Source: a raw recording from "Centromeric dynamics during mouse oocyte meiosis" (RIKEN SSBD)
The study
Confocal time-lapses of mouse oocytes in meiosis, made to study SUMO, PIAS ligases, Sgo2 and PP2A at centromeres, and centromeric cohesion. This is one raw recording of many, not chosen for what it shows, so it may be uneventful.

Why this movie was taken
The oocyte expresses mNeonGreen-PIAS(dn)-Rec8f-CENP-C, a dominant-negative PIAS tethered to kinetochores through what is, by its name, a cleavable Rec8 fragment. Sister recordings use a version named non-cleavable (nc). The file name itself does not mention PIAS; the caption does. Left panel: fluorescence, maximum projection of 10 planes 2.6 µm apart; green is the mNeonGreen fusion, magenta is H2B-mCherry (chromosomes). Right panel: transmitted light, middle plane only. Field 30 µm, 0.119 µm per pixel; 145 frames about 5.58 min apart, 0 to 803.1 min. The stage at the first frame is not recorded, and no treatment time is given. Whole-field jumps are probably the microscope re-centring. Images are smoothed, gamma 0.8, with one fixed contrast per channel, so a weak channel can be mostly background. Bleaching is uncorrected; one frame is missing and black. Depth is lost in the projection.

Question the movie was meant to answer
Where is the green fusion over time, and how do the chromosomes behave, in an oocyte carrying this tethered construct?

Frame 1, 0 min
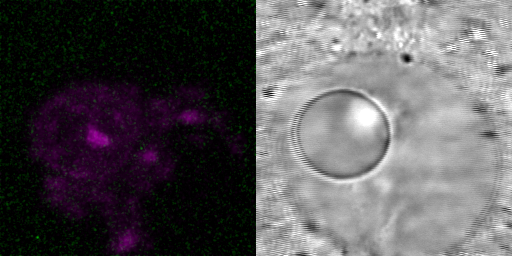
This mouse oocyte is in late prophase I, at the germinal vesicle stage; nothing yet shows whether it is still held in arrest or has been released. Its germinal vesicle is intact, a smooth nucleus roughly 25 µm across set in granular cytoplasm, and it holds one large, round nucleolus about 11 µm wide. H2B-mCherry shows decondensed chromatin draped over and around the nucleolus and extending into the nucleoplasm. The few brighter clumps are probably chromocentres, where pericentromeric heterochromatin gathers, and no individual bivalents have formed.

In other mouse oocytes, CDK1 activation breaks down this nucleus, 20 bivalents condense, and a spindle aligns them over several hours. At anaphase I, separase cleaves Rec8 cohesin on the arms, while Sgo2 and PP2A protect centromeric Rec8 so that sister chromatids stay paired until meiosis II.

The construct should use CENP-C to bring dominant-negative PIAS to kinetochores, interfering with local SUMO ligation. Its Rec8 fragment is presumably a separase site, which would release the PIAS and mNeonGreen part from the CENP-C anchor when separase acts. The movie can therefore test whether the fusion occupies kinetochores, when it leaves, and whether chromosomes align and segregate.

For now the mNeonGreen channel holds only scattered speckle, with no foci on the chromatin clumps, so the fusion is either not yet made in quantity or too dim to detect.

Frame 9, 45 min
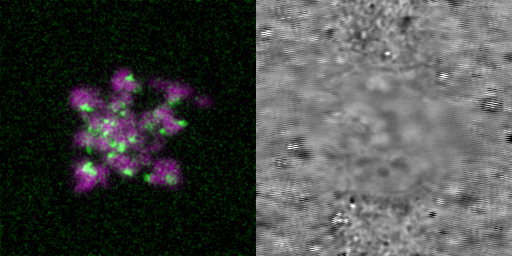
The oocyte has resumed meiosis and broken down its germinal vesicle. The nuclear outline and large nucleolus fade between about 17 and 28 min, as expected when CDK1 disassembles the lamina and nucleolus. A granule-poor zone still marks where the nucleus was. Over the same minutes the draped chromatin draws inward and condenses into a compact cluster about 15 to 17 µm across, with lobes that are probably bivalents or small groups of them.

The fusion first shows faintly at 28 min, is in discrete foci by 33 min, and is bright by 39 min, many foci at the edges of lobes, as expected for kinetochores bound through CENP-C. This rapid appearance at breakdown suggests that it was kept out of the nucleus or that CDK1 promoted its CENP-C binding. Sister oocytes support that link: in one that kept its nucleus until about 105 min, foci appeared only at about 114 to 120 min. New translation could still contribute. The foci are not aligned, so this is early prometaphase I, with the presumed Rec8 linker apparently still holding.

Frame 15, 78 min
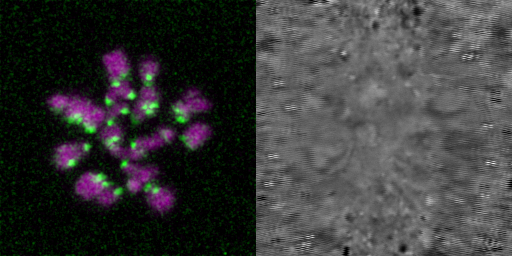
The oocyte's chromosomes are becoming individual bivalents and moving outward, as expected in prometaphase I when a microtubule ball forms among them. The compact cluster loosens gradually, its crowded side staying together until about 67 min. By 78 min the chromosomes form a more open radial array about 19 µm across, with clear gaps and shorter, sharper bodies, consistent with continuing condensation.

The fusion stays in compact foci, so the tether appears intact. Many peripheral bivalents now have their foci on the inward side and their arms outward. In other mouse oocytes, microtubules push arms outward while kinetochores face the ball's centre, before bipolarity and stable end-on attachment. Microtubules are unlabelled, so that cause is inferred, but faint radiating streaks in transmitted light fit it.

The granule-poor zone keeps a visible border through about 67 min, then blurs, probably as cytoplasm mixes in. There is no metaphase plate yet, and no obvious effect of the tethered PIAS.

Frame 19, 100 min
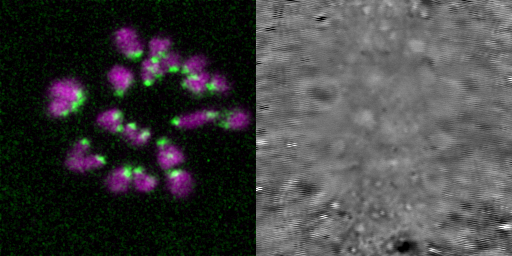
The oocyte remains in prometaphase I, and its bivalents are spreading outward around a clearing centre. The array widens steadily from about 19 to 24 µm along one axis but barely changes along the other, and a chromatin-poor space opens by 89 to 95 min. In other mouse oocytes, a growing microtubule ball moves chromosomes to its surface, where they form a prometaphase belt as the spindle elongates. This may be that stage, but the projection cannot separate a ring from a hollow shell, and the two bivalents still crossing the middle could lie above or below it.

Most peripheral bivalents keep their fusion-marked kinetochores inward. One becomes a clear V by 100 min, with foci at both inward tips and its joined arms outward, suggesting linked homologues not yet stably bioriented. Another stays rod-like, with foci near both ends, so it may be stretched between opposing pulls.

The foci persist without obvious loss, so the linker still appears uncut. The radiating streaks are no longer distinct, leaving the spindle's shape unknown.

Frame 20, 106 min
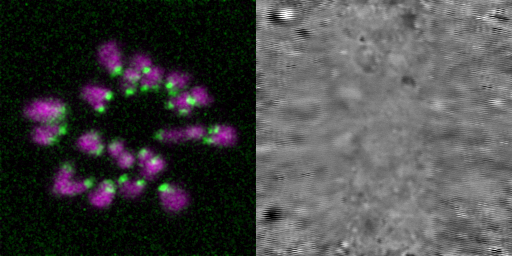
The oocyte is still in prometaphase I, with its bivalents reorienting and clearing the middle of the array while its overall size hardly changes. Allowing for a shift shared by all the chromosomes, the two bivalents that crossed the centre move about 0.5 to 0.8 µm toward one side, widening the chromatin-poor space. A bivalent on the opposite side moves slightly outward and now shows two fusion-marked kinetochores at separate inward corners, so both homologues probably still face the inferred microtubule mass. A crowded group at one edge resolves into two bodies.

These small, independent movements fit changing lateral microtubule contacts before stable biorientation, although rotation or depth changes could also expose hidden foci. The rod-like bivalent now abuts a rounder neighbour, so its length is partly overlap and its far kinetochore cannot be assigned; tension along it is possible but unproven.

The fusion dims on a few central bivalents but stays bright elsewhere. Separase should release it from all kinetochores together, so focus or overlap is likelier than cleavage.

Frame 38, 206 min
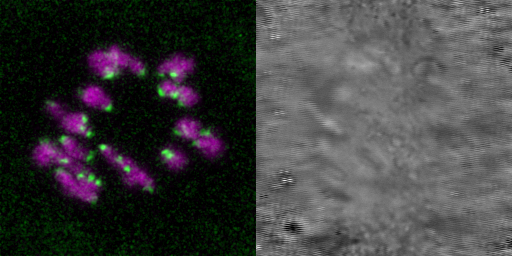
The oocyte is still in prometaphase I, but its bivalents are probably passing from a ring around the microtubule mass toward bipolar attachment. Through about 173 min they stay rounded, most with fusion-marked kinetochores facing inward, while those inside the array join its rim and leave an open centre. This fits the prometaphase belt known from other mouse oocytes, where chromosomes move along a spherical spindle to its future equator (PMC12457643), although a shell seen in projection remains possible.

Between 173 and 206 min several bodies lengthen and come to lie along roughly the same diagonal. One slender body, nearly 8 µm long, carries foci at its ends and along its middle, so it may be two stretched bivalents end to end. Oblique transmitted-light streaks run similarly, suggesting a spindle axis with kinetochores beginning to be pulled toward opposite poles. No plate has formed.

The rod-like bivalent shortens beside its rounder neighbour between about 117 and 139 min, so any stretch along it was brief. The fusion remains in foci, giving no sign of linker cleavage.

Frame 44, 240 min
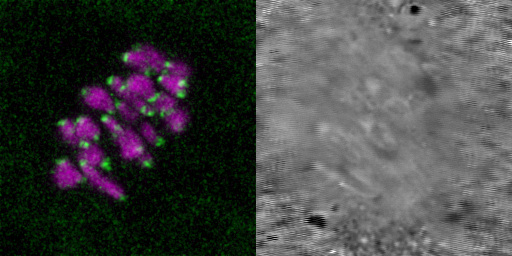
The oocyte is gathering its bivalents into a broad, loose band across the inferred spindle, a step toward a metaphase I plate, probably as homologous kinetochores attach to opposite poles. The open array closes mainly between 212 and 229 min, and the last outlying bivalent joins by 234 min. The resulting band is about 21 µm long but now only about 12 µm across. Many bivalents lie across it with fusion-marked kinetochores at opposite ends, parallel to the transmitted-light streaks, replacing the earlier inward-facing arrangement. This supports biorientation along the inferred spindle axis. A tilted prometaphase belt turning edge-on could also narrow the projection without shortening it, so rotation probably contributes, and a true plate cannot yet be claimed.

The long file reaches about 13 µm at 218 min, then resolves into shorter bodies, supporting the idea that it was several bivalents end to end. Alignment remains uneven, with some foci deep inside the band. The homologues stay joined and the fusion stays on kinetochores, so nothing indicates separase activity yet, and the tethered PIAS has not prevented this gathering.

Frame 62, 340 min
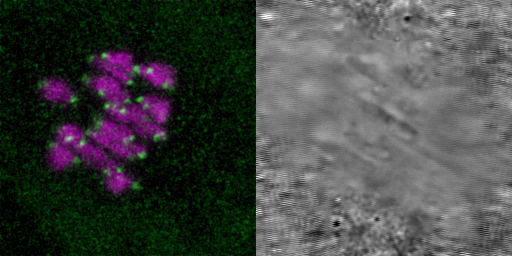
The oocyte has not tightened its band into a plate: its bivalents point along a common spindle axis but remain scattered along it. The chromosome mass broadens from about 12 to 16 µm along that axis and shortens from about 21 to 18 µm across it, and rotation of a tilted belt probably explains part of the earlier narrowness.

Many bivalents lie parallel with fusion-marked kinetochores at opposite ends, consistent with biorientation, yet their centres keep shifting. One or two sit off toward one inferred pole from about 290 min. The outlier at 340 min carries foci at both ends, the poleward one faint, so it may be bioriented but off-centre. In other mouse oocytes, repeated attachment correction repositions bivalents for hours, so this need not reflect the tethered PIAS.

The transmitted-light streaks sharpen, but some coincide with bivalents and are not spindle fibres. The fusion foci dim modestly and gradually, as bleaching could explain. They stay on joined homologues, so separase has probably not yet acted.

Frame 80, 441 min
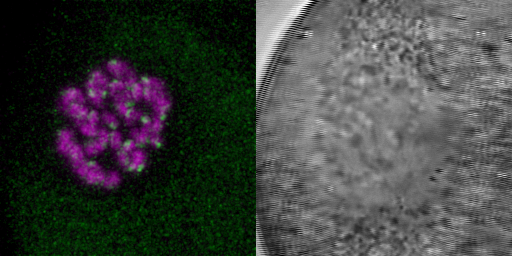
The oocyte assembles an almost complete metaphase I plate, then its spindle apparently swings toward the viewing axis as it nears the cortex. The outlying bivalent joins the band by about 357 to 374 min, but one strays off the same face again at 379 to 390 min, so late congression is still being corrected. By 407 min the chromosomes form a band about 18 µm long and 10 µm across, with many bivalents parallel to the streaks and fusion-marked kinetochores toward both faces, although one still protrudes at 418 min. The tethered PIAS therefore delayed alignment at most.

At 424 min the streaks turn steeper and the plate opens. By 441 min the streaks are gone and bivalents appear as a rounded, gapped disc about 13 by 15 µm, as expected of a plate seen end-on. The oocyte edge also enters the field from about 429 min, by 441 min about 6 µm from the chromosomes, consistent with the actin-driven spindle migration known in other oocytes; rolling of the whole cell could contribute.

Loss of alignment, or early anaphase with two overlapping sets, cannot be excluded. Fusion foci are dimmer but still on chromosomes, so widespread linker cleavage is not evident.

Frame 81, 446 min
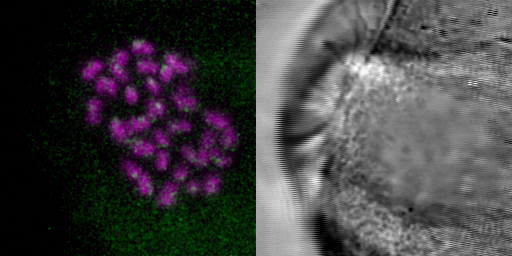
The oocyte has probably entered anaphase I, with homologues coming apart as separase cleaves arm cohesin. In one interval the crowded disc of about 13 by 15 µm resolves into roughly 30 smaller, well-spaced bodies, spread about 22 µm along one diagonal and 14 µm across, while the total H2B signal stays the same. The count exceeds the 20 bivalents expected, so many bodies should be separated homologues, each probably still a pair of sisters. The spread looks like two partly overlapping discs, as expected if the spindle still points partly along the viewing axis. Scattered bivalents or premature sister separation remain possible.

The fusion's foci dim by about a quarter but hardly fall in number, and a similar brief dimming occurred at 429 min. This could be the start of linker cleavage, but the H2B signal dims slightly too, and a focus shift would do the same. Release of the PIAS and mNeonGreen part is therefore not shown.

The cortex becomes deeply creased beside a granule-poor zone, probably as actomyosin begins reshaping it for polar body extrusion, but no polar body is distinct yet.

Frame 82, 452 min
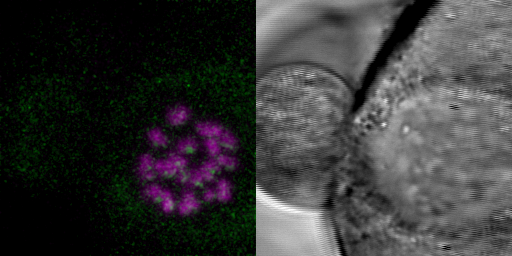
The oocyte is now extruding what is probably its first polar body. The creased cortex becomes a smooth, rounded lobe about 17 µm across, joined to the oocyte along a deep cleft, as expected when actomyosin squeezes cortex and cytoplasm outward during anaphase I. The lobe contains diffuse mNeonGreen signal, so it has taken in cytoplasm carrying the fusion. A cytoplasmic bridge may remain, because the middle plane cannot show whether the neck is closed.

The two-lobed spread of bodies has become one rounded group, about 13 µm across with roughly 20 bodies, lying inside the oocyte. The H2B signal in view falls by about half in this one interval. Both fit one set of homologues retained as sister pairs, with the partner set carried out of view. The partner set is not visible in the lobe and probably lies beyond the field edge or imaged depth; this halving makes an empty lobe, with all chromosomes kept behind, unlikely.

Fusion foci persist on the retained chromosomes. They number about half as many as before, as expected when half the kinetochores have left, and are only a little dimmer, so any release of the fusion is at most partial.

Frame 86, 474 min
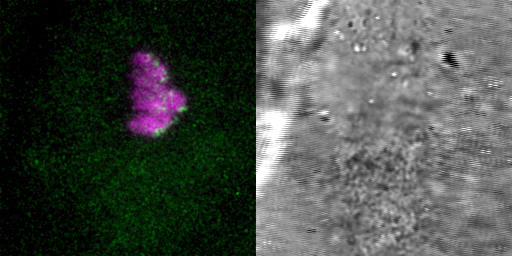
The oocyte's retained chromosomes are gathering into a telophase-like mass, as expected late in meiosis I. Roughly 20 separable bodies in a 13 µm disc remain loose through 457 min, crowd together by 463 to 468 min, and form a crescent about 10 by 7 µm by 474 min. A turn from end-on to side view probably adds to the narrowing.

The fusion now lines mainly the convex face, toward the oocyte interior. A bivalent plate would carry kinetochores on both faces, so this one-sided pattern strengthens the case that homologues separated, with kinetochores leading poleward and arms trailing. The foci fade at 457 to 468 min to about half their brightness before anaphase, then partly recover by 474 min as the mass compacts. Separase cutting the linker could cause the fading, but sister oocytes whose linker is named non-cleavable fade by about as much after anaphase, so depth and spreading are as likely. Because foci persist, cleavage is incomplete at best; Sgo2–PP2A protection or newly bound fusion could explain that.

The lobe's profile shrinks from about 17 to 8 µm by 463 min and is indistinct by 474 min. It may have shifted out of plane or retracted, so completed polar body extrusion is unproven, and the partner chromosomes remain unseen.

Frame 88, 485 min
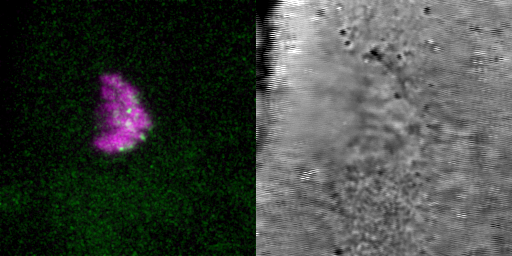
The oocyte is holding its retained chromosomes as one compact late-meiosis I mass, which tightens only slightly, from about 10.5 to 9.5 µm long, as the notch in its profile fills. Individual sister pairs are no longer separable. The mass and the visible cortex shift together by about 4 µm, so cell rolling or re-centring explains the movement better than chromosome transport.

The fusion remains on the convex, interior-facing side and resolves into a few sharper, slightly brighter foci, two of them now seen within the mass. A partial turn of its kinetochore face toward the viewer is likely, although kinetochore clustering or renewed binding to CENP-C as separase activity falls could contribute. The chromosomes therefore still carry tethered fusion after anaphase I.

A smooth, granule-poor zone now lies between the arm side and the cortex, fitting an organelle-excluding spindle midzone or an actin-rich cortical domain. Neither polar body nor partner chromosomes are visible, so completion of cytokinesis is still unproven.

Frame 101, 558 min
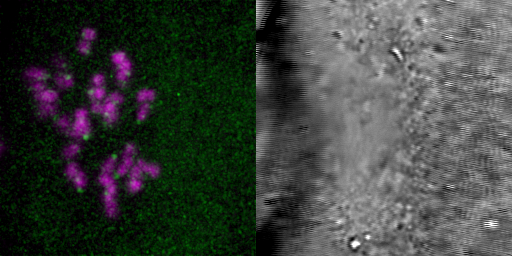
The oocyte is leaving the meiosis I–II transition and appears to be in prometaphase II, its retained chromosomes released from the late-meiosis I mass without aligning. The mass stays about 10 to 11 µm long through 508 min. It then loosens quickly: one group detaches by 524 min, the chromosomes form a chain about 20 µm long by 535 min, and by 558 min they scatter over about 22 by 14 µm. A new spindle expanding among them probably drives this, and faint streaks in the granule-poor zone fit that. An end-on turn could add breadth but not the separation into individual bodies.

Many bodies are two-lobed, so sister pairs may persist. The count, roughly 20 to 30 with overlap, cannot exclude premature sister separation, which poor protection of centromeric cohesin would produce.

The fusion foci become brighter and more numerous at 496 to 508 min, nearly as bright as just before anaphase, from rebinding, tight packing or a better view. They weaken somewhat as the chromosomes scatter but stay on many of them, so much of the fusion is still tethered. Signal at the field edge could be another chromosome or partner material.

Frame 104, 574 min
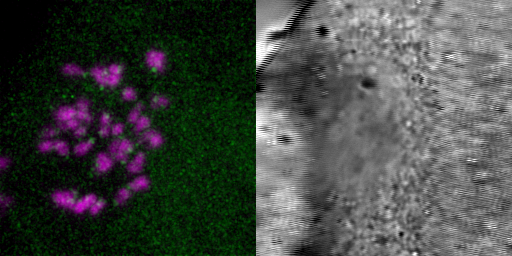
The oocyte remains in prometaphase II, with its chromosomes still unaligned and being repositioned, probably by a new spindle. They occupy about 20 by 15 µm, much as before, but their arrangement changes at every step, with too much reshuffling to follow individuals. By 574 min several line up in an arc at one rim while others fill the middle, which would fit a shell around a microtubule mass. The rounded granule-poor zone beneath them supports this, but shows no clear spindle axis.

Many bodies now look shorter and rounder, and the count is nearer 25 to 30. Sister pairs turned end-on or further condensation could explain the shape, and overlap limits the count, but premature sister separation becomes harder to dismiss.

The fusion survives as about 20 small, dim foci, about as many as at 558 min, so tethered PIAS is still detectable on many chromosomes.

Two chromatin bodies appear at the field edge by 569 min, beside a pale lobe against the oocyte. They may be polar body chromosomes, which would favour completed extrusion, although outlying oocyte chromosomes remain possible.

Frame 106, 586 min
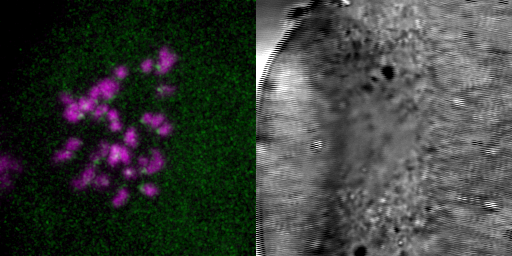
The oocyte is still in prometaphase II, and its chromosomes keep changing neighbours without forming a plate, probably because microtubule contacts remain unstable on the new spindle. The rim arc seen at 574 min breaks up by 580 min. By 586 min the bodies form several loose files and clusters over about 19 by 14 µm, so that arc was a passing arrangement rather than the start of alignment. Rotation of the spindle could account for part of this.

Several bodies look two-lobed again, compatible with sister pairs, but others are single and rounded. The count stays near 25, so premature sister separation remains unresolved. The fusion persists as small, dim foci on some chromosomes, with no clear recovery or further loss.

A shift of the oocyte brings more of the pale lobe into view, and the edge chromatin appears as a larger, blurred mass overlying it. This strengthens the case for a polar body holding the partner chromosomes, although closure of its neck is still unseen.

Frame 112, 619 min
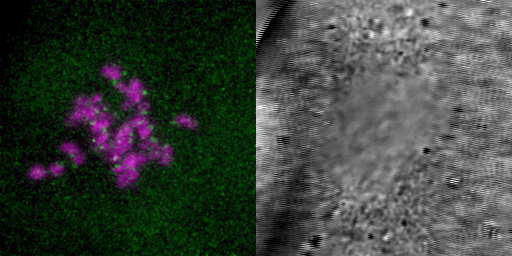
The oocyte is partly gathering its chromosomes on the meiosis II spindle, but several remain unaligned. The scattered array, about 19 by 14 µm, draws together mainly between 591 and 602 min. By 619 min most bodies form an uneven main group about 15 by 12 µm. Oblique streaks cross the broad granule-poor zone, so a spindle axis is probably emerging, with the main group lying roughly across it. An end-on or tilting spindle could add to this impression.

One body leaves the group on the polar-body side by 597 min, and by 619 min small bodies lie on both sides along roughly the streak direction. Unstable or one-sided attachment probably holds them off-centre. Single sisters would behave this way, but unaligned sister pairs could too; the two-lobed outlier may be such a pair.

The fusion persists in small foci. They look more numerous at 619 min, but only in that one frame, so a better view is likelier than new binding. The diffuse cytoplasmic signal begins a slow rise, which ongoing synthesis could explain. The pale lobe and its chromatin move mostly out of view, leaving closure of its neck unresolved.

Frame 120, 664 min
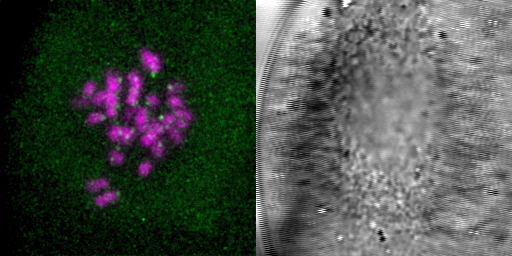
The oocyte is still in prometaphase II and has not built on its partial gathering, so the emerging spindle axis noted at 619 min was not sustained or has tilted out of view. The main chromosome group opens around a chromatin-poor centre at 630 to 636 min, then keeps rearranging. By 664 min it is a loose array about 14 by 15 µm with no plate. The oblique streaks are lost and the granule-poor zone becomes narrower and rounder, which fits a spindle seen more end-on but also one that is poorly organised.

Outliers on the cortical side change in number and position. At 664 min two short rods lie side by side there. They could be separated sisters or two neighbouring sister pairs, and attachment to one pole could hold either off-centre. The overlapping count remains around 25 to 30, so premature sister separation is plausible but unproven.

The number of fusion foci stays roughly level at about 20, with a few brighter ones at 658 to 664 min. The diffuse cytoplasmic signal keeps rising, so new fusion is probably still being made and could feed some rebinding.

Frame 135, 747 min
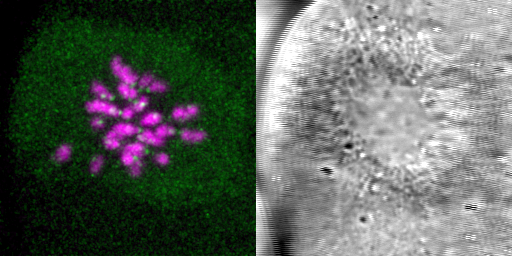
The oocyte is still in prometaphase II more than three hours after its late-meiosis I mass dispersed, with a spindle probably present but unable to hold its chromosomes in a plate. The outlying pair rejoins by 680 min, and the array opens around a chromatin-poor centre at 692 min. From 703 min many bodies become rods pointing outward, with fusion-marked kinetochores toward the interior, as in prometaphase I. By 747 min the main group is still about 14 µm across.

Other bodies stray to opposite sides, one by 697 min and bodies on both sides at 708 to 725 min. Streaks cross the granule-poor zone, which tapers at one end by 736 min, so these may be chromosomes drawn toward opposite poles. Single sisters could behave this way, but one rod at 736 min has two adjacent foci at its edge, fitting an intact pair. A mixture is possible.

The fusion foci are slightly brighter and more numerous from 692 min, while the cytoplasmic signal has roughly doubled since 586 min. Continued synthesis with rebinding, or a better depth, could explain both; tethering clearly persists.

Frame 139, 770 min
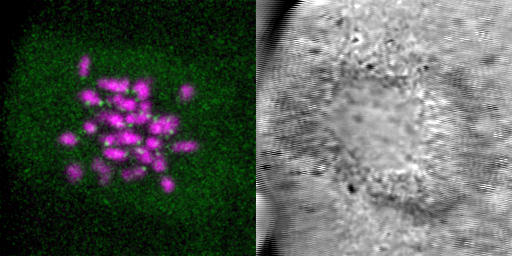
The oocyte still cannot form a metaphase II plate, and its chromosomes are spreading further rather than congressing. At 747 min most lie in one main group. By 758 min they separate into well-spaced bodies, and at 770 min they span about 16 by 16 µm, with outliers on every side.

One short rod works free of its neighbour by 764 min, and another body moves outward in the next interval. Unstable attachment could allow both, and outliers on all sides fit a poorly focused or tilted spindle better than movement to two poles. Many inner rods do lie roughly parallel at 770 min, hinting at an axis that may again be brief.

The clearer spacing brings the count to roughly 27 to 30, above the 20 sister pairs expected. Several small outliers show at most one fusion focus. This strengthens the case for some premature sister separation, although unequal retention of homologues at anaphase I or two-lobed pairs counted twice remain possible.

Small foci persist, so residual tethering continues.

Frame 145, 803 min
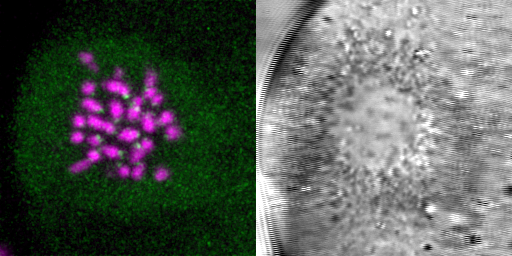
The oocyte ends the recording still in prometaphase II, more than four hours after its chromosomes dispersed, having drawn most of them in without forming a plate. Between 775 and 786 min the parallel rods give way to a more radial array, many with fusion-marked kinetochores inward and arms outward. The 770 min axis was therefore brief. By 803 min the array spans about 13 by 15 µm over a rounded granule-poor zone, fitting a microtubule mass without stable biorientation, or a spindle seen end-on.

One cortical-side body drifts outward by 781 min and is unseen from 798 min, so it either rejoined or left the imaged depth. The count remains near 27 to 30, leaving premature sister separation likely for some pairs but unproven.

About 20 small foci persist, only modestly dimmer than before anaphase, so the movie never shows a lasting release of the fusion; uncleaved linker or rebinding of newly made protein could explain that. Edge chromatin reappears, probably in the polar body. One sister oocyte with the same construct gathers its meiosis II chromosomes compactly and ones with the non-cleavable version also have strays, so the failed alignment cannot simply be blamed on the tethered PIAS.

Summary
Meiosis I segregates homologues: kinetochores attach bivalents to a spindle, then separase cuts arm cohesin while protected centromeric cohesin keeps sisters paired for meiosis II. This oocyte begins with an intact germinal vesicle, which breaks down at about 17–28 min as chromatin condenses. Bivalents spread into an open array by 100–206 min, with many fusion-marked kinetochores facing inward, probably around a microtubule mass. They form a convincing, nearly complete metaphase plate only by about 407 min. The plate apparently turns end-on by 441 min, and homologues probably separate by 446 min. A polar-body-like lobe protrudes at 452 min, when the chromatin signal in view halves, although closure of the lobe is never seen. The retained chromosomes gather into a compact mass by 474 min, with kinetochores toward the oocyte interior. That mass disperses at about 513–558 min, and the chromosomes then rearrange until 803 min without a lasting metaphase II plate. Roughly 27–30 bodies remain, so premature separation of some sisters is likely but unproven.

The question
The movie answers this partly. The fusion is undetectable at 0 min, occupies kinetochores from about 28–39 min, and stays there through prometaphase and metaphase I (to 441 min), dimming slowly. At anaphase the number of foci halves, as the loss of half the kinetochores predicts, and the foci fade to about half their brightness by 457 min before largely recovering by 508 min. Sister oocytes with the linker named non-cleavable fade by about as much, so this movie does not show separase releasing the fusion. About 20 foci persist to 803 min, while the diffuse cytoplasmic signal roughly doubles between 586 and 747 min, so newly made fusion may rebind. Bivalents align and probably segregate (407–452 min), so the construct does not block meiosis I. The chromosomes then fail to align in meiosis II (586 and 803 min). Another oocyte with the same construct gathers its meiosis II chromosomes compactly, and three with the non-cleavable version also have strays, so the failure varies between cells. Without an untethered control it cannot be attributed to tethered PIAS, and the projection prevents firm sister counts.

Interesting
1. The fusion reaches kinetochores only as the nucleus breaks down. Other oocytes show the same link, including one whose breakdown came about 85 min later, so the timing follows breakdown rather than the clock. Nuclear exclusion or CDK1-promoted CENP-C binding could explain this; new translation alone is less likely. I am confident of the timing, not the cause. Adding a nuclear localisation signal, or blocking CDK1 or translation, would separate them.

2. The fusion lines the interior-facing side of the chromosomes at 474–485 min and persists afterward, although a separase-cut linker should have shed it. It could be protected by Sgo2–PP2A, uncleaved because it exceeds separase capacity, or newly made, as the rising cytoplasmic signal allows. Persistence is clear; the source is uncertain. Photobleaching cytoplasmic fusion after anaphase would test rebinding, and Sgo2 depletion would test protection.

3. Chromosomes disperse after anaphase I and never hold a plate, while the count exceeds 20. Counted the same automated way, which misses dim or touching bodies, late frames of this oocyte give about 25 bodies and the compact sister 14–19. Lost sister cohesion could prevent biorientation, but a defective spindle or unequal homologue segregation could also explain it. Failed alignment is fairly certain; sister separation is only likely. Labelled microtubules, full-depth imaging and centromere counts in chromosome spreads, compared with control oocytes, would distinguish these.

